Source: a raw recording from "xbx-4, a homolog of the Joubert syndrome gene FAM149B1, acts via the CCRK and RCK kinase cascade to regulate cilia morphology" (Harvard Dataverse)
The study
The authors film GFP-tagged XBX-4 in sensory cilia of live C. elegans, in wild type and in dyf-18 mutants (DYF-18 is the worm's CCRK kinase), in AWA, amphid (head) and phasmid (tail) neurons.

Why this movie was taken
It is one recording of many, collected to make kymographs and measure particle velocities in the two genotypes. The deposit includes recordings used for kymographs and others filed as not moving or discarded; which group this one belongs to is not stated. It shows the tail of a dyf-18 mutant, imaged at the phasmid cilia. Grey is XBX-4::GFP, expressed from the xbx-4 promoter (promoter and tag order inferred from the file name). Dendrites and tissue autofluorescence may also appear; no structure is labelled. Single plane, one channel (488 nm), 205 frames, 0.301 s apart, 0 to 61.4 s; 512 x 512 px, 0.133 µm per pixel (field about 68 µm). No stimulus is recorded; age, immobilisation and orientation are unknown. Light smoothing, fixed contrast with gamma 0.5 (brightest spots may clip), no bleach, drift or focus correction.

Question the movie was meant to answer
In a dyf-18 mutant, how is XBX-4::GFP distributed in phasmid cilia, and does any of the signal move along them over about a minute?

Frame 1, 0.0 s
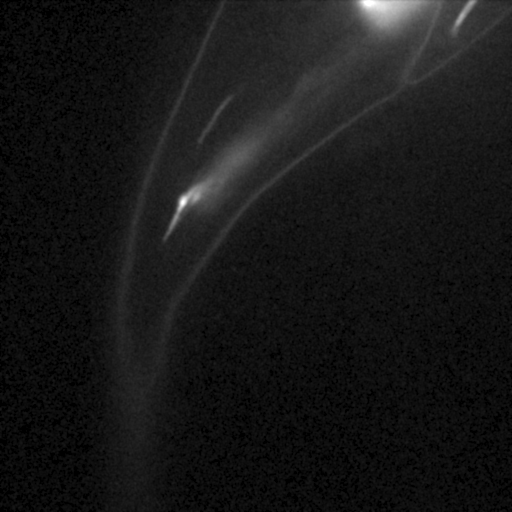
The phasmids are the worm's tail chemosensory organs. On each side, the PHA and PHB neurons send dendrites from cell bodies in the lumbar ganglia toward the tail tip, each ending in a cilium within a channel formed by sheath and socket glia. Cilia make no protein themselves, so intraflagellar transport (IFT) trains supply them: kinesin-II and OSM-3 run outward and dynein returns, in other studies at about 0.5 to 1.5 µm/s. The kinase DYF-18 (CCRK) helps control cilium length and IFT. The movie tests whether XBX-4::GFP still enters cilia and travels along them without it.

In this mutant, XBX-4::GFP does reach a cilium. It is most concentrated in a bulb at the dendrite's end, probably the ciliary base, and extends at lower level along a tapering shaft about 6 µm long pointing toward the tail tip. A weaker spot beside the bulb may be the partner neuron's base. The hazy band leading forward to a bright, probable cell body fits out-of-focus dendrites. The body outline and separate short streaks are probably cuticle or autofluorescence, though other cilia are possible.

The shaft shows no distinct particles. A basal pool could mean gated entry, docking or accumulation, and one frame cannot reveal movement. A train would cross this shaft in roughly 4 to 12 s, so 0.3 s sampling should catch it.

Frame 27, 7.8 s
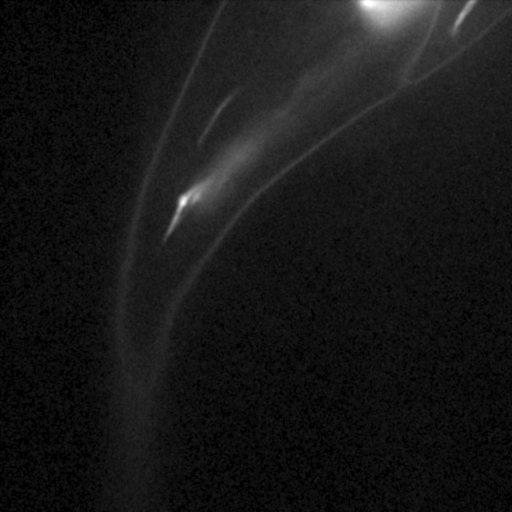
The cilium keeps its overall XBX-4::GFP distribution for these 8 s: the probable base stays brightest, the shaft keeps its length and lower signal, and the weaker neighbouring spot persists. Within that steady pattern a faint patch of signal begins to creep outward. From about 5.4 s it can be followed along the shaft, from 1.7 to about 2.4 µm beyond the base by 7.8 s, at roughly 0.3 µm/s. It stands only about 5% above the local shaft, so it emerges from many successive frames rather than from any one of them.

Outward movement at this pace would suit kinesin-2 carrying XBX-4 away from the base, although one faint feature is weak evidence and drifting or diffusing protein is possible. The speed is low for IFT: in other work on phasmid cilia, kinesin-II moves at about 0.1 to 0.35 µm/s only while crossing the transition zone, roughly the first micrometre, and speeds up beyond it (PMC11043347). Nothing comparable returns toward the base. Small changes in the dendritic haze are no larger than the frame-to-frame noise and show no protein transport.

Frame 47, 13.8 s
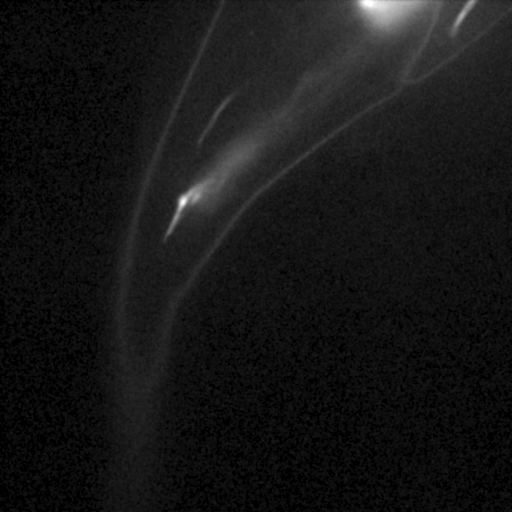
The cilium continues to move a little XBX-4::GFP outward while its overall distribution stays the same, brightest at the probable base and weaker along the shaft. The faint patch seen earlier reaches about 3.4 µm by 11 s, still at roughly 0.3 µm/s, and a second sets out near 1.7 µm at about 11.7 s, reaching about 2.2 µm by 13.8 s. Two successive features at similar speed make slow, motor-driven outward transport more likely than random fluctuation.

At this pace a load would need about 20 s to travel the whole shaft, so the 12 s expected for an ordinary slow train is too short a test here. Neither base nor shaft visibly fills or empties, so the moving fraction must be small, or replaced as it leaves. The weaker neighbouring patch stays in place beside the dendritic strand entering the bright base. A fixed second ending, perhaps the partner neuron's ciliary base, therefore fits better than a particle leaving the first one.

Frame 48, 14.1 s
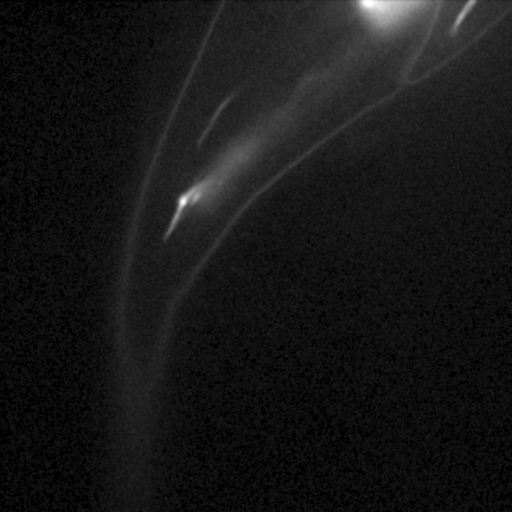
The cilium shows no detectable redistribution of XBX-4::GFP over this single 0.3 s step. The bright pool stays at the probable base and the shaft signal remains continuous. At ordinary IFT speeds a train would advance about 0.15 to 0.45 µm in this time, and at the slower 0.3 µm/s of the features followed here, only about 0.1 µm, well below the optical blur, so one step cannot test transport.

The dendritic region looks slightly different, but strand, patch and forward streak vary independently and within their usual frame-to-frame scatter, so neither dendrite remodelling nor a tail movement is needed to explain it. The patch's persistence still fits a second neuron's ending, though this plane cannot establish its identity.

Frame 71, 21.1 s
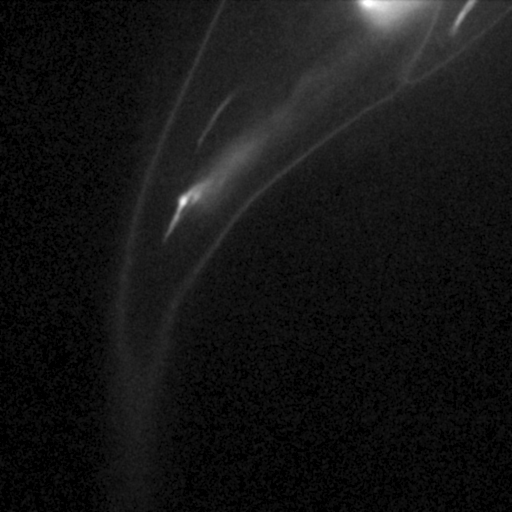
The cilium keeps most of its XBX-4::GFP at the probable base, with a continuous lower level along an unchanged shaft, but faint signal keeps moving outward within it. Over these 7 s one feature can be followed from about 2.6 µm beyond the base at 14.7 s to nearly 5 µm by 21.1 s, at about 0.3 µm/s. This is the third outward movement at similar speed, and still nothing comparable travels back. The slight swelling about 2 µm out at the end lies where a weaker outward feature would be, but that one barely exceeds the noise.

The base has dimmed by several percent since the start, and the probable cell body and the separate streak have dimmed too, so gradual bleaching explains this better than protein leaving. The darker surroundings at 21.1 s are a separate momentary fluctuation.

The neighbouring patch stays in place and seems in this frame to merge, on its forward side, with the strand entering the base, leaving a dark gap. This could be two overlapping dendrites or a lobe of one ending, or no more than noise at the edge, so the partner-neuron reading remains only probable.

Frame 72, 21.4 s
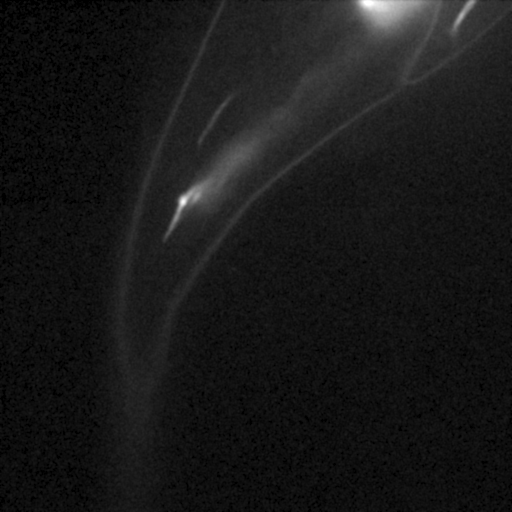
The cilium shows no redistribution of XBX-4::GFP that can be judged over this 0.3 s step: the probable base stays brightest and the shaft keeps its length and continuous signal. The faint swelling on the shaft is less evident, but that does not count against transport. At the 0.3 µm/s seen along this shaft a feature would shift only about 0.1 µm, and its contrast, about 5%, is similar to the shaft's random change from one frame to the next.

The neighbouring patch again looks like a separate, elongated body, much as at 14.1 s. A dendritic ending would not remodel and revert this quickly, and the difference lies within normal scatter, so one stable structure is probably being seen through noise. The surroundings brighten sharply, even outside the worm, while the cilium does not, so this is a fluctuation in illumination or detection.

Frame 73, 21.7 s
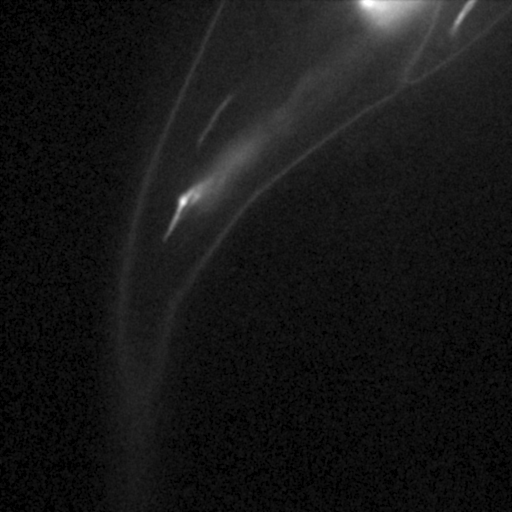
The cilium does not visibly redistribute XBX-4::GFP over this 0.3 s step. The probable base keeps its bright pool, and the shaft keeps its length and smooth, continuous signal. No swelling stands out near 2 µm, which neither supports nor excludes the weak outward feature there, because a single frame cannot separate such low contrast from noise.

The neighbouring patch again seems to join the strand entering the base on its forward side. A dendritic ending is unlikely to remodel back and forth this quickly, and the change is within ordinary frame-to-frame scatter. The patch could still be either the partner neuron's ending or a lobe of the same dendrite.

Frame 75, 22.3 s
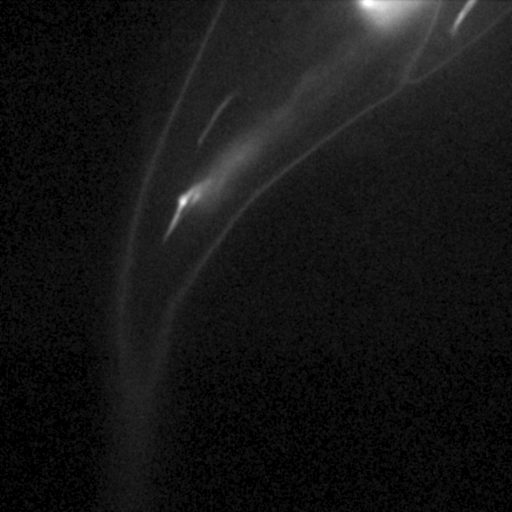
The cilium again holds its XBX-4::GFP in place over these 0.6 s, with the brightest pool at the probable base and a smooth, continuous signal along a shaft of unchanged length. A train at typical IFT speeds would move about 0.3 to 0.9 µm and none is evident, but the slow outward features of this cilium would shift only about 0.2 µm. The one followed since 14.7 s has reached the outer shaft, about 5 µm from the base, where the signal is too weak to see it advance over so short a time.

The neighbouring patch looks like a separate, elongated body once more and stays at the same spot. Its repeated joining and parting shows no progressive trend, so it says nothing about XBX-4 transport or dendrite remodelling. The largest brightness change lies outside the worm and is an imaging fluctuation.

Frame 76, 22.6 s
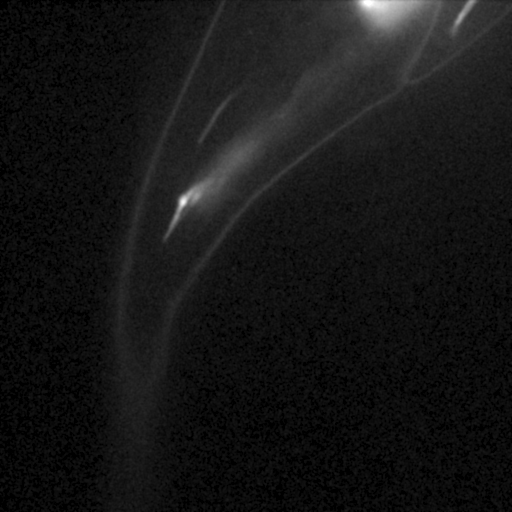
The cilium shows no detectable movement of XBX-4::GFP over this 0.3 s step. The probable base keeps its bright pool, and the shaft keeps its length and smooth signal. One step is too short to show the slow outward movement found over longer stretches of this shaft, so it adds nothing for or against transport. A large base-enriched pool that is tethered, or that exchanges evenly with the shaft, still fits alongside a small moving fraction.

The neighbouring patch stays in place. It and the short streak farther forward look slightly softer, but both changes are within their normal frame-to-frame scatter, so they indicate neither XBX-4 leaving the patch nor a movement of the tail. The patch's identity remains unresolved.

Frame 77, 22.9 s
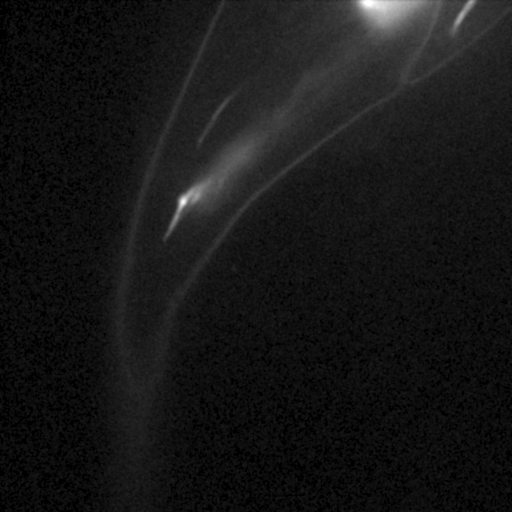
The cilium again keeps its XBX-4::GFP in place over this 0.3 s step, with the brightest pool at the probable base. The shaft looks slightly uneven about 2 µm beyond the base, near where the swelling appeared at 21.1 s. At 0.3 µm/s a moving feature would have advanced only about 0.5 µm since then, so another load following it, a fixed irregularity in the axoneme or its XBX-4 content, and noise are all possible. The step is barely above frame-to-frame flicker and cannot decide between them.

The neighbouring patch stays put and looks a little sharper, within its normal scatter, which shows no XBX-4 entering or leaving it.

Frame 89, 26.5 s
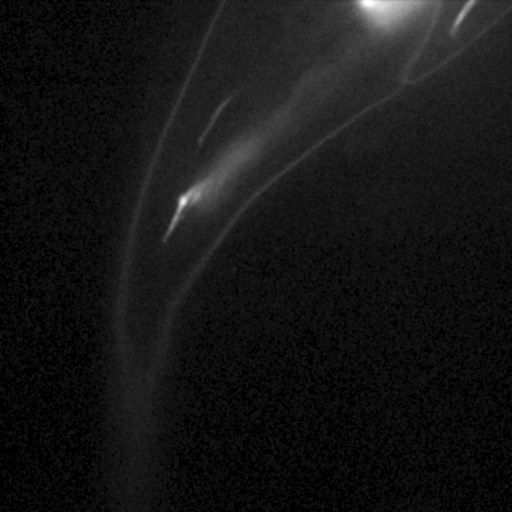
The cilium resumes clearer outward movement of XBX-4::GFP within an otherwise steady pattern, with the brightest pool still at the probable base. The feature followed since 14.7 s reaches about 5.6 µm, near the shaft's end, by 24 s. A new one appears about 2.2 µm beyond the base at 24.7 s and reaches about 2.7 µm by 26.5 s, and another is under way ahead of it near 3.9 µm. They stand roughly 8% above the local shaft and move at about 0.2 to 0.3 µm/s, so several loads now share the cilium, spaced by little more than a micrometre.

The repeated outward direction favours motor-driven transport over a fixed irregularity near 2 µm. Bright, fast trains crossing in a few seconds remain absent. The surroundings are momentarily darker at 26.5 s, so the slightly dimmer base is not evidence that protein left. The neighbouring patch stays put, still consistent with either a second ending or a lobe of the same dendrite.

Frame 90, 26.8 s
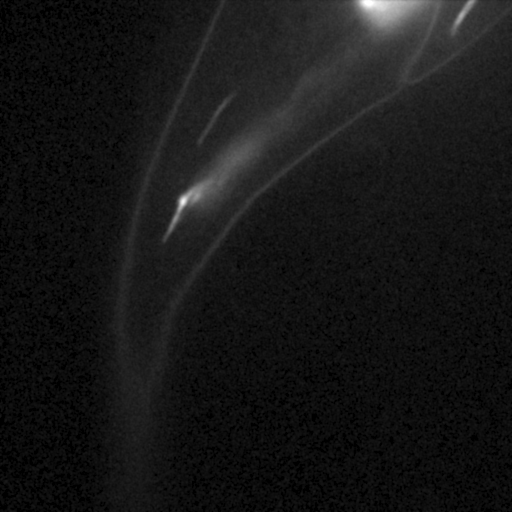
The cilium does not visibly redistribute XBX-4::GFP over this 0.3 s step, and at the pace of its two current outward features, near 2.8 and 4.0 µm beyond the base, each would advance less than 0.1 µm. The probable base keeps its bright pool, and its slightly more elongated look is within the flicker between neighbouring frames, so it is not a departing load.

The neighbouring patch and the dendritic haze also change a little. Changes that broad are too fast for motor-driven cargo, and strand and patch do not change together, so imaging noise is likelier than tissue movement. The area outside the worm has brightened again, which supports reading the dimming at 26.5 s as an imaging fluctuation rather than protein loss.

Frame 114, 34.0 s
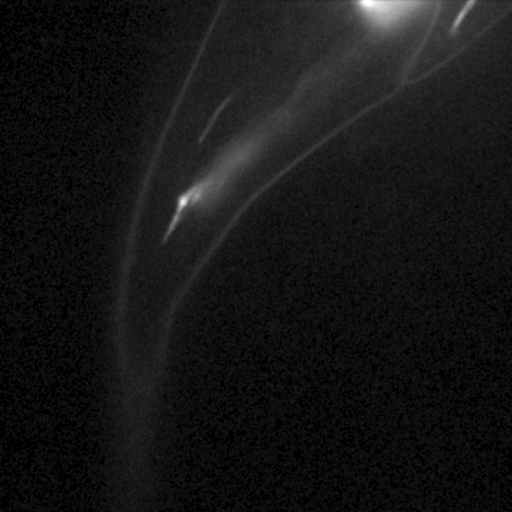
The cilium carries XBX-4::GFP slowly outward through most of these 7.2 s. The two features already under way advance side by side until about 31 s, the inner one to about 3.9 µm and the outer one to about 4.9 µm beyond the base, at roughly 0.25 and 0.2 µm/s. Another follows from about 3.3 µm at 31.6 s and is near 3.8 µm at 34.0 s. Their parallel paths are hard to explain by a focus change, which would brighten or dim the shaft together.

No comparable feature moves back toward the base, so return traffic is either dimmer or carries less XBX-4. The pool at the probable base remains brightest and the shaft keeps its length, so the load in transit is small beside the resident protein. A faint broadening 2 to 2.5 µm out at 34.0 s may be a further load or a local irregularity. The base and the separate streak dim only gradually, as bleaching would produce.

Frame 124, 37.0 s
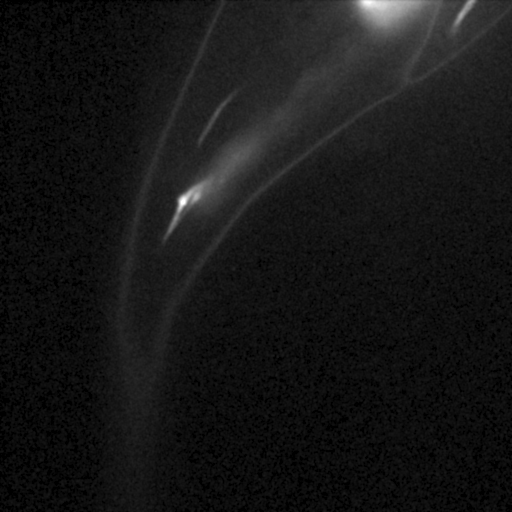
The cilium holds the same base-enriched XBX-4::GFP pattern and its latest outward feature continues, from about 3.8 µm beyond the base at 34.0 s to about 4.4 µm by 36.4 s. Then, within the last 0.3 s, the tail shifts and the dendritic ending comes into better focus. The probable base brightens by about 30% in one frame, and the strand entering it, the neighbouring patch and the unconnected forward streak brighten with it. Cargo could not fill separate structures at once, so this is a small tail or focus shift rather than XBX-4 arriving from the dendrite.

The sharper view helps with the patch: it is now a compact body separated from the strand by a dark gap, with a faint extension of roughly 2 µm toward the tail tip, beside the first shaft. A second ciliary base with a dim or out-of-focus cilium would look like this, so the partner-neuron reading gains support over a lobe of one dendrite.

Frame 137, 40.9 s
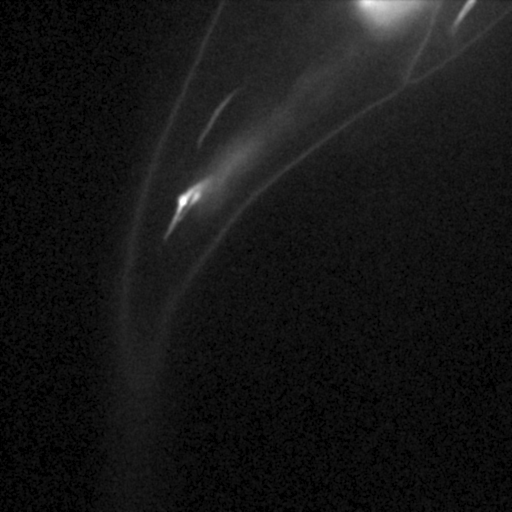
The second dendritic ending now looks like a ciliary base with its own shaft, and XBX-4::GFP appears to travel along it. The refocusing finishes within about 0.6 s and brightness then holds, which reveals an extension running from the patch toward the tail tip and meeting the first shaft about 2 to 2.5 µm beyond the bright base. In phasmids, PHA and PHB cilia are known to share one glial channel, so two converging cilia would fit, although the cells are unlabelled.

From about 38 s a thickening on this extension moves outward, from about 3.1 to 4.1 µm from the centre of the second base by 40.9 s, or about 0.3 µm/s. The focus is steady by then, so slow outward transport explains it better than a focus shift. It matches the speed found along the first shaft, so both cilia probably share the same slow traffic. Where the two overlap, some features assigned to the first shaft may belong to the second.

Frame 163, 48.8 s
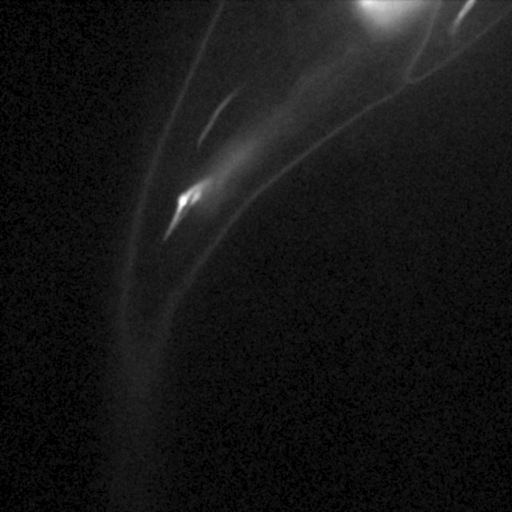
The thickening on the second cilium completes its outward run: it reaches the first shaft, about 4.6 µm from the second base, by about 42.4 s, still at roughly 0.3 µm/s, and is lost in the shared signal where the two cilia overlap. Its loss from the extension is therefore better explained by arrival at the junction than by a shift out of focus, because the second base dims by only a few percent over these 7.9 s.

Afterwards neither cilium shows a clear moving feature until about 49 s, so visible loads are intermittent. The first cilium keeps its bright base and its continuous, weaker shaft signal at unchanged length. The extension fades to a faint band that still converges on the first shaft, as expected once its moving load has passed. The persistent band supports two converging cilia, probably PHA and PHB.

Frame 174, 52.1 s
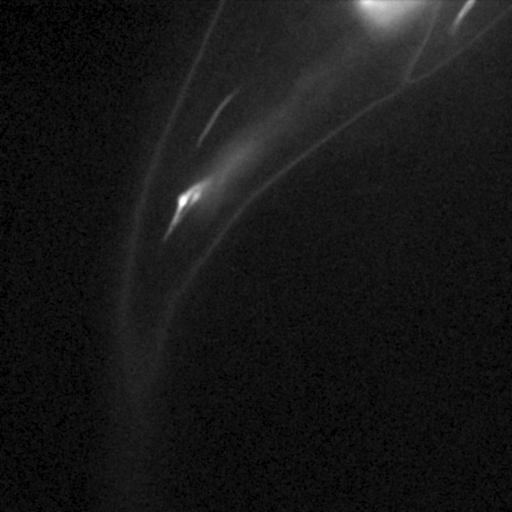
The second cilium sends another load of XBX-4::GFP outward while both probable bases hold their pools. A brightening on its extension moves from about 3.3 µm from the second base at 49 s to about 4.6 µm by 52.1 s, at roughly 0.4 µm/s, again ending where the extension meets the first shaft. The slight unevenness about 2.5 µm out on the first shaft at 52.1 s lies at this junction, so it is probably this load arriving rather than static overlap alone.

On the first shaft a much fainter feature also creeps outward just beyond the base, from about 1.1 to 1.7 µm, but it is near the noise. The base and shaft show no net change, so the moving fraction remains small. The surroundings, including the body outline, brighten momentarily at 52.1 s, which is an imaging fluctuation and not XBX-4 moving.

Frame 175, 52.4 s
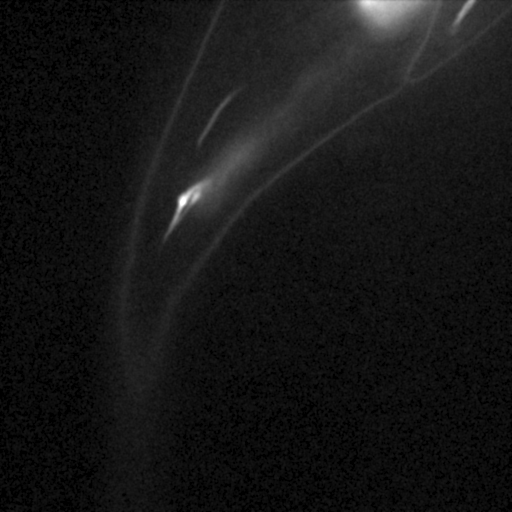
Neither cilium visibly moves XBX-4::GFP over this 0.3 s step: the first probable base keeps its bright pool, and its shaft keeps its length and continuous, weaker signal. The unevenness about 2.5 µm out looks smoother, but the load that has just reached this junction would shift only about 0.1 µm, so a single step cannot confirm or contradict its movement.

The second probable base stays in place, and its narrow extension still converges on the first shaft. Small differences at the base's forward side and in the separate streak are within normal frame-to-frame scatter. The surroundings darken back to their usual level, as an imaging fluctuation would. The extension continues to support two converging cilia.

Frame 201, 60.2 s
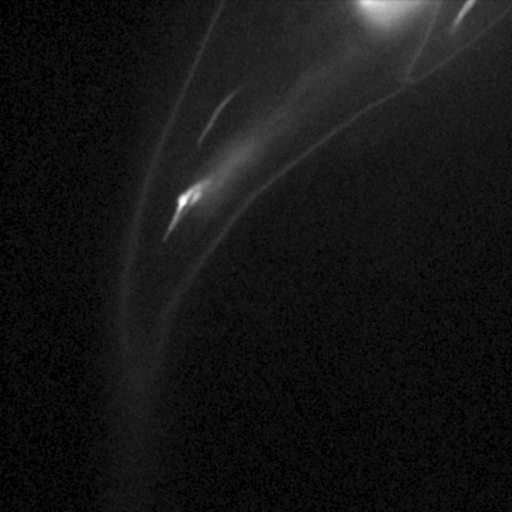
The first shaft carries its clearest load of XBX-4::GFP outward as the recording nears its end. A bright patch appears about 2.3 µm beyond the base at 53.6 s and moves to nearly 4 µm by about 59.9 s, at roughly 0.25 to 0.3 µm/s, standing about 12% above the local shaft. The faint thickening seen 3.5 to 4 µm out at 60.2 s is this same load, so it has a track from the region where the two cilia meet. Because it starts there, it could travel in either cilium.

The steady outward path over 6 s, longer than any frame-to-frame fluctuation, fits kinesin-2-driven transport better than overlap or a focus change. No load of similar contrast returns. Both bases keep their pools and the first shaft keeps its length, so most XBX-4 is resident and only a small part moves at any moment. In this dyf-18 mutant, then, XBX-4 enters the cilia and moves outward slowly; one mutant animal alone cannot show that losing DYF-18 causes the slow pace.

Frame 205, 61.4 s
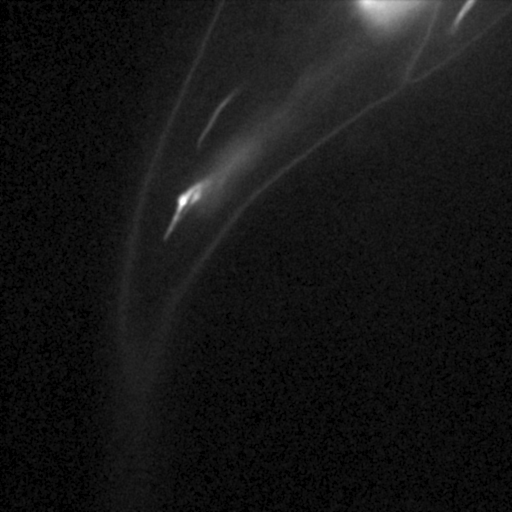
The first cilium ends the recording with its XBX-4::GFP still concentrated at the probable base and a continuous, weaker signal along a shaft of unchanged length. The outward load that had reached 3.5 to 4 µm becomes less distinct, while the shaft looks uneven about 2 to 2.5 µm out. One particle running back between these spots in 1.2 s would need about 1.2 µm/s, a plausible dynein speed, but no inward path joins them, and no inward movement of similar contrast was found earlier. The inner unevenness is more likely a new load, overlap with the converging second cilium, or noise, and 1.2 s is too short to tell.

The second base stays in place, and its faint extension still converges on the first shaft. The mutant thus retains a large, stable ciliary pool of XBX-4 with a small fraction moving slowly outward.

